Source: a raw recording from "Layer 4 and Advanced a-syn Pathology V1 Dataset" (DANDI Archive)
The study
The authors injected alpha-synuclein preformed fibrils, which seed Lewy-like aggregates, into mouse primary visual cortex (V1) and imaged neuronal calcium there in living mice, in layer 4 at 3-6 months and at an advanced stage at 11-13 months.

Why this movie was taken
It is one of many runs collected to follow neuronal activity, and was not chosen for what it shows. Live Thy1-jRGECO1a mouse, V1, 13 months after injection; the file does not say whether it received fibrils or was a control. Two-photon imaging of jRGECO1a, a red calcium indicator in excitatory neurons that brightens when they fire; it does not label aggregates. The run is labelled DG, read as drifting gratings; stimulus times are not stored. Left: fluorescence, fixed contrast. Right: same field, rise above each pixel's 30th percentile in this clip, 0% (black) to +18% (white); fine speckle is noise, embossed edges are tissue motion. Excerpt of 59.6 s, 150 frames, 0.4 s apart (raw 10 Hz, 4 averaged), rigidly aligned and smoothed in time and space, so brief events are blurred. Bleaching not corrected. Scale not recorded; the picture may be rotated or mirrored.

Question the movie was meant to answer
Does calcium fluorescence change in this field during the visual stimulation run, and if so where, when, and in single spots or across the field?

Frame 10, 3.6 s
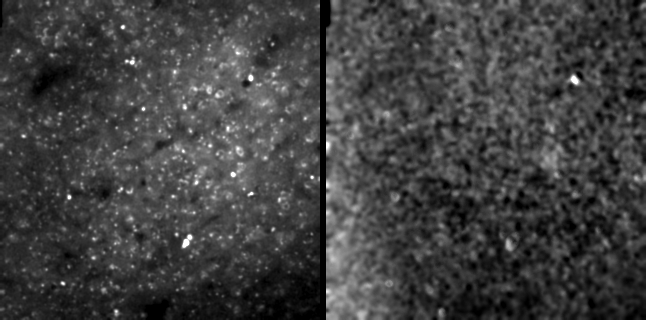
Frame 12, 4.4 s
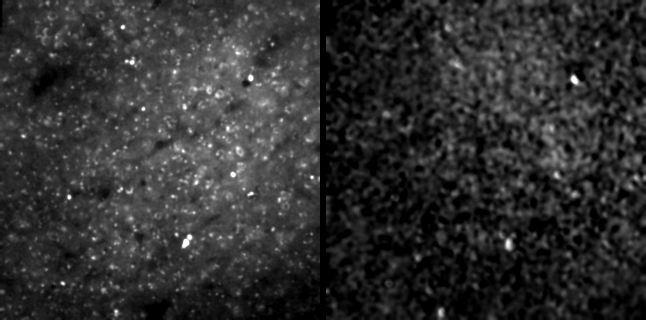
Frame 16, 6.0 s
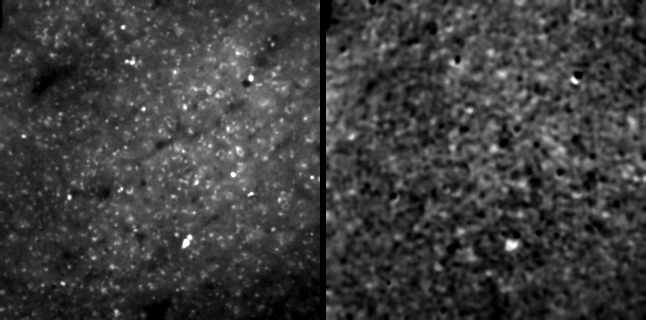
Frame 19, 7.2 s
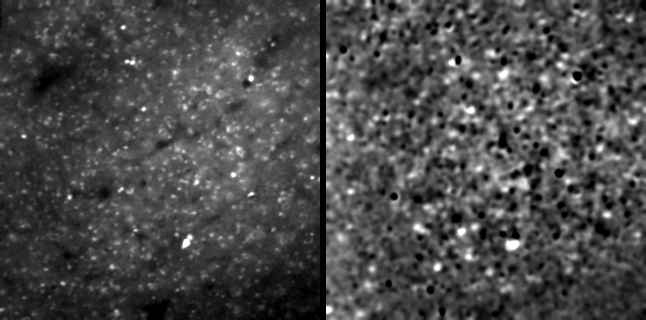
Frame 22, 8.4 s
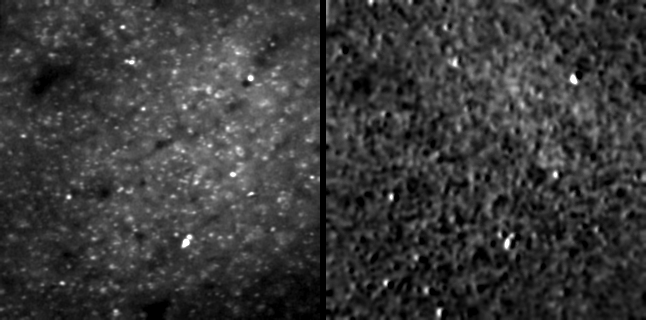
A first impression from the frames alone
Neuropil on one side of the field rises and collapses on a roughly 4 s beat. Seen: broad sheets, not single cells, rise by up to about 12% and collapse within about a second near 3.6, 7.6, 15.2, 19.6, 23.2, 26.8, 31.2, 35.2, 39.2-39.6, 43.2, 47.6 and weakly 59.2 s, strongest at one edge. The beats near 11.6 and 55.2 s are missing. According to my summary, the same period leads in other grating-labelled runs but not in two spontaneous runs. Established: gratings can drive V1 neuropil more reliably than neighbouring somata. Inference: axons and dendrites are driven by a repeating stimulus. The unexplained part is the locality: it could be a retinotopic patch, input from an active area just outside the field, a tilted imaging plane crossing a more responsive depth, or uneven indicator brightness. Stimulus-locked body movement remains open, although the 47.6 s sheet rose and fell while displacement was steady.

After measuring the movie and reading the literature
Mouse visual cortex background pulses every four seconds
In four of four recordings labelled as grating shows, from two mice, the diffuse calcium glow of visual cortex pulses every 4 seconds over much of the picture, and two spontaneous-activity recordings show no beat of the stronger runs' size, so it is most likely an ordinary response to a repeating visual stimulus, although stimulus times were not stored.

What cannot be tested comes first: the file stores no stimulus times, running or pupil, so that gratings cause this beat is inferred.

The sheets are real. The diffuse glow of the lower-left corner rises by up to 14% and falls within about a second, at nearly all the listed times, with the stated gaps. 12 of 15 beats in the lower-left tile reach 2%. The reader missed pulses about half a cycle away, at 2.0, 10.4, 13.6, 21.2, 50.0 and 53.6 s. The whole-field trace folds at 4.0 s (p<1/4000), although peak times alone do not single out that period when it is searched (p=0.15-0.28).

The rhythm follows the run label. 4 of 4 DG runs, from 2 mice, carry it in the whole-field trace, in 58, 64, 64 and 30 of 64 tiles; 2 of 2 spontaneous runs have it in no tile. I checked whether those controls could have shown it. Injected at strongest-tile size, three of the four runs' beats are recovered in 15-16 of 16 spontaneous tiles, but the weak beat of 16238443 is not, and the main run's weaker whole-field beat is often missed. The contrast thus holds for strong beats only. Phases from recording start are close within each mouse, and beat sizes over six shared beats of mouse 1161 correlate (global r=0.79, n=6), suggestive of a fixed schedule.

Motion and focus regression leaves the beat in 4 of 4 runs, though the 7.6 s pulse sits in a defocus episode and focus tracks the global trace in both 1127 runs (r 0.50, 0.68). Monitor light is unlikely: beats vary, and one dark gap rises 1.0 raw unit against 3.2 in its flank. But in the left strip amplitude barely depends on brightness, so that rival is reduced, not closed. One bright spot, probably a cell, joins in above its surround. Averaging and smoothing were the same in all movies; aliasing of a faster signal is unlikely but needs the raw frames.

The locality claim needs narrowing. The beat falls from 4.6% at the left to 1.1-1.3% at the right rather than stopping; the display made it look confined. The same mouse's other DG run is weakest centrally and strongest at the edges. Edge optics, tilt or retinotopy are possible and untested.

Grating-driven neuropil, broad and more reliable than cells, is published (PMC5519560), and jRGECO1a V1 responds to gratings (PMC6181368). Only indicator and cohort differ. No dataset paper was found. Fibril treatment is unknown. A sound but ordinary finding.

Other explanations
Monitor light reaching the detector, about 8%. For: periodic, large fractional change in dim areas, nearly brightness-independent amplitude in the left strip, and it too would be locked to the run label. Against: beats missing and variable, amplitude several-fold different across a frame, 1.0 vs 3.2 raw units in one gap vs flank, amplitude proportional to brightness along the top of 16238494 (r 0.77).
Tissue motion or focus as sole cause, about 6%. For: 23% of corner variance, focus fold p=0.009 in 16238442 and focus correlations above. Against: beat survives regression in 4 of 4. The model uses in-plane shifts and focus scores and cannot remove all axial motion.
Stimulus-locked arousal, pupil or running: not excluded, no behaviour stored; a possible part of the response.
Retinotopic patch or active neighbour as a contributor to the left bias: about 35%; phase within the field is nearly uniform, which decides nothing.
Spontaneous slow rhythm, about 4%: would have to sit at 4.0 s in 4 of 4 DG runs.
Processing: 0.4 s averaging, 1-2-1 smoothing and alignment were applied to all six movies and gave no 4 s beat in the two spontaneous ones. They blur pulse width and could alias a faster periodic signal (for example near 2.25 or 2.75 Hz), attenuated by averaging; variable, missing and half-cycle pulses argue against, raw 10 Hz data would settle it. Excerpting cannot create the beat, but 15 cycles limit the statistics. The dF/F display threshold did create the look of confinement.
Fibril pathology: not testable; treatment unstated.

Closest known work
Nearest: PMC5519560 (opened in passages): two-photon L2/3 mouse V1, moving gratings; neuropil responses more reliable and more strongly modulated than cells, noise correlations coherent to at least 200 um. Same: broad grating-linked neuropil signal. Different: OGB and GCaMP6s, known stimulus times, not an aged fibril-study cohort. Left as new: only the indicator and cohort, plus an edge-weighted gradient that is unexplained and probably partly optical.
PMC6181368 (opened in passages): Thy1-jRGECO1a, V1 responses to 1 Hz drifting gratings in 8 directions, neuropil subtracted; widefield visual responses of 10-15% at the retinotopic position of a drifting checkerboard. Same indicator, promoter and area.
PMC8643497 (opened in passages): cortical two-photon imaging after striatal alpha-synuclein seeding; subtracts neuropil, and the passages read report no grating-evoked neuropil.
PMC12119086 (not opened, abstract): haemodynamic occlusion in two-photon imaging, a general caution.

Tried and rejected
Additive light leak: not favoured, though the left strip alone looks additive. Darkest corners not used: 74-94% of their pixels touch the display floor in three of the four DG runs. Motion regression removed 23% of corner variance but not the beat. Peak-time test with searched period not significant. Control check: adding the DG runs' global beats to spontaneous global traces without motion regression failed for the two weaker ones (95: p=0.26 in both; 43: p=0.99 and 0.13) and succeeded for 94 (p=0.03, 0.001) and 42 (p=0.004, <0.001); hence the tile-level and motion-regressed checks of a check. First script failed on a plotting error, rerun as a check.

